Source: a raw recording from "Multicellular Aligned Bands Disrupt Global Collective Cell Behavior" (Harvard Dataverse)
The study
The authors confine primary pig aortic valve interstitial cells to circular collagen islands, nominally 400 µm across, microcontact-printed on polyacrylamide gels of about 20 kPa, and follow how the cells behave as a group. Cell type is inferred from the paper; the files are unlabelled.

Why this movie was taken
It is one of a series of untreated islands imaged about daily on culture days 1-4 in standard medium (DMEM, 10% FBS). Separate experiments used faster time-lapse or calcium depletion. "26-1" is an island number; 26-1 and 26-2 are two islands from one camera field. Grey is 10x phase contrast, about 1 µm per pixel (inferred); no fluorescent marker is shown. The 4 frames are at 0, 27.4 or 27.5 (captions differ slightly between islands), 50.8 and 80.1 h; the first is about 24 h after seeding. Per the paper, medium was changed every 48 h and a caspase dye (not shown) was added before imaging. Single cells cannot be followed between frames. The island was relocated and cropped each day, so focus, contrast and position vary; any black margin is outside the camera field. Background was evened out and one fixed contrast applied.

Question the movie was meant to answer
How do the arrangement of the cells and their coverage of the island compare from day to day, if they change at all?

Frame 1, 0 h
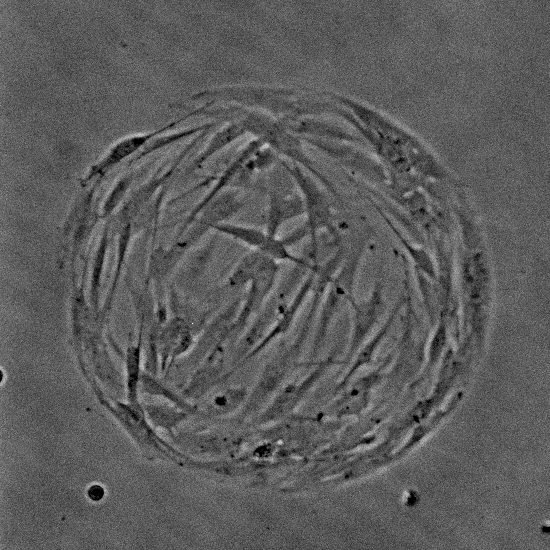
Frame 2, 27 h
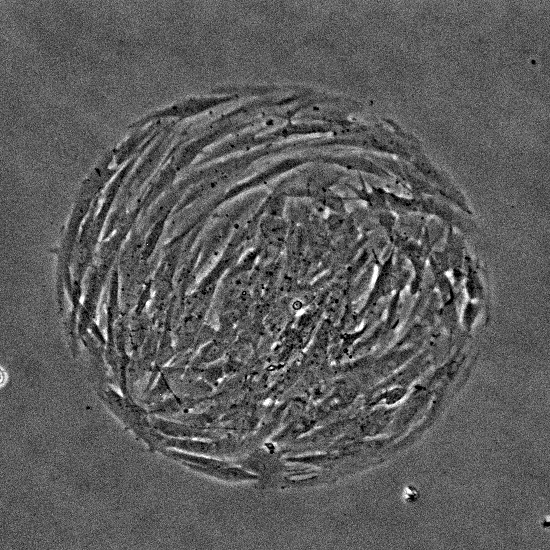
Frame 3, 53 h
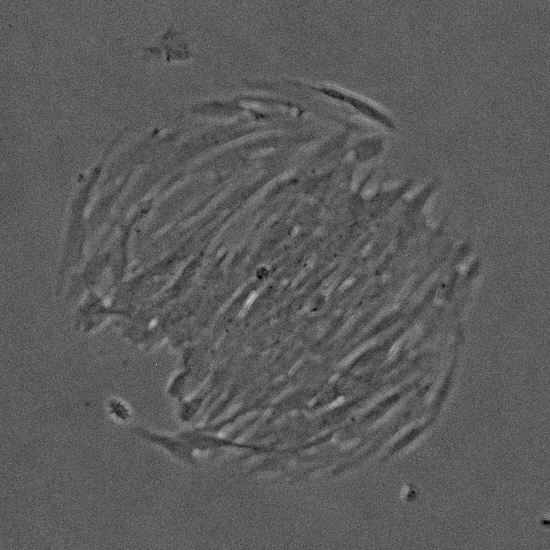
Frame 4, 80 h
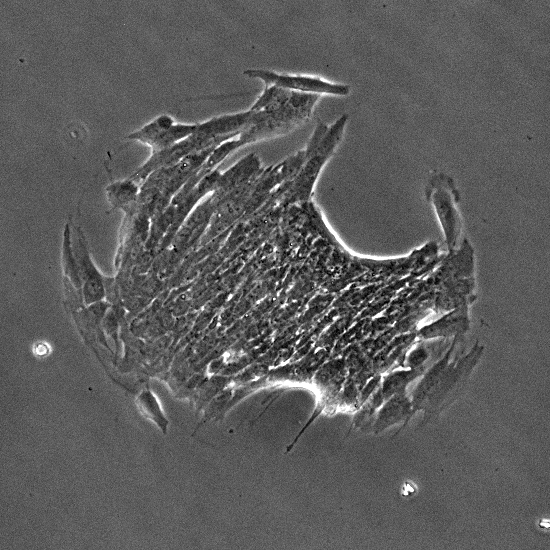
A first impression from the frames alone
Two bites of similar depth have opposite fates. At about 51 h the opposite bites are similarly deep (about 75-85 µm in the notes). By 80 h the upper-right one has deepened to about 130 µm with a smooth bright edge, while the lower-left one is partly covered by flatter, lower-contrast cells. Depth alone therefore did not decide between opening and re-covering. Inference: the side that first builds a continuous contractile edge may keep retracting, while a side with free cell ends or surviving rim strands to crawl along may refill. A local difference in collagen or cell death is an alternative.

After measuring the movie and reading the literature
One gap widened, its opposite mostly refilled
On one small island of heart-valve cells, a gap that had opened by day 3 grew about fourfold in area by day 4, while a larger gap on the opposite side was mostly covered by cells again; this was the only one of four deep gaps we measured that refilled.

No test of cause could be run: there is no actin, force, collagen or death image, and 29 hours separate the two frames. What follows is what was seen on one island, then a count on others.

The round island of valve cells was covered to its rim on days 1 and 2. By day 3 it had lost cells at its upper right and lower left, at opposite ends of the diagonal band of aligned cells. A day later the upper-right gap had grown about fourfold in area and from 61 to 116 px in depth, while about 63% of the lower-left gap was covered again (57-72% across placements of the outline). Pixels are about 1 µm, inferred. Automatic masks agree in direction but show weaker refilling.

This is not a focus effect. With frame 4 reduced to the contrast and noise of frame 3, its lower-left cells would still read at 2.0-2.3 times background; frame 3 gives 1.24. Fixed debris lines up to about 5 px.

The starting gaps were not alike, however. Lower-left was about twice as large and probably deeper. The bigger gap refilled, so size on day 3 did not decide the outcome here. The first reader overlooked a third change: the bottom, covered on day 3, opened to about 98 px. Empty area rose from 8% to 29%, so refilling was local.

The proposed rule, that a smooth continuous edge keeps retracting, is not shown. On day 3 both edges were ragged, and upper-right was the less arc-like. Smooth arcs appear only on day 4 and may follow retraction. A rim strand ran along the bottom stretch that then opened. A smooth edge formed soon after day 3 cannot be excluded.

Across four islands I traced four day-3 gaps deeper than 50 px: one refilled, two grew and one stayed the same. None of the three other islands has a deepen-and-refill pair. Two islands made large new openings where day 3 showed almost none. So refilling is the exception, and chance remains a fair account of why one gap did it.

My best account is patchy loss of anchorage in a contracting sheet, with re-spreading at one site. A shift of the sheet toward lower-left is the strongest rival; the left rim staying in place and the retracting bottom argue against it, but do not exclude it.

The source paper could not be opened; its record does not mention this. Gaps that heal or persist, and closing by crawling versus cables, are known from a model and from epithelia. This is one modest new instance.

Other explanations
1. Whole-sheet shift (~25%): losing the upper-right anchor let the sheet relax toward lower-left, covering that gap without crawling. For: ~55 px deepening faces ~52 px of cover. Against: the left rim stayed at radius 207-213 px (208-218 before), the bottom retracted upward, and the covering cells look flatter. A shift of the interior past a fixed rim is not excluded with daily frames.
2. Local collagen loss or cell death (~15%, may combine): both sites were covered on days 1-2 and lower-left again on day 4, so collagen was not simply absent there. Collagen torn away at upper-right stays possible; no caspase or collagen channel.
3. Focus, contrast or registration artefact (<5%): contrast-degraded control and fixed debris.
4. Rotation carrying the lower-left gap to the bottom (<5%): needs ~55 degrees one way; orientation moved ~10 degrees the other way (coherence only 0.25 in frame 4) and upper-right stayed in place.
5. Chance difference between two gaps: fits the 1 of 4 count and cannot be excluded for any general rule.

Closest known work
Nearest opened: PMC13469578 (passages read), a model in which monolayer holes heal or persist and tangential cells stabilise a hole; same contrast of fates, but a simulation of internal holes, motivated by MDCK experiments. Left as new: one observed pair of edge gaps, on one valve-cell island, with the larger refilling.
PMC4309897 (passages read): keratinocyte gaps close by crawling where adhesive and by contractile cables, with a strongly contrasting phase edge, where not; same edge types, but those edges close gaps.
PMC12527913 (passages read): crawling at convex, purse-string at concave epithelial edges; differs in cell type, and gaps close.
PMC13274700 (passages read): dense fibroblast sheets peel from edges and shrink most along alignment; no refilling in the passages read.
PMC8478414 (passages read): fibroblasts condense on circular patterns; no such gaps in the passages read.
PMC10334361, source paper: could not be opened; record only.

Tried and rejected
Automatic texture masks swell over bright halos in frame 4 and leak in low-contrast day-3 frames; the sector correlations of day-3 and day-4 gaps (r -0.04, -0.17, 0.42, 0.06) are therefore not relied on. 15-1 lower-left as a second refill: hand tracing shows no net change. 25-1 top: enlarged sideways, little deeper, so not a second clean deepening. Rotation of the sheet and a gap faked by blur were tested and rejected. The right half of the degraded-image display in a check was wrongly offset (black); only the numbers were used. Could the processing have made it? Each frame is a single phase image divided by its smoothed background, with no projection or averaging; that does not remove or add cells, but it can strengthen bright edges, so edge brightness is not used as evidence of an actin cable. The one-day spacing hides everything between 50.8 and 80.1 h.

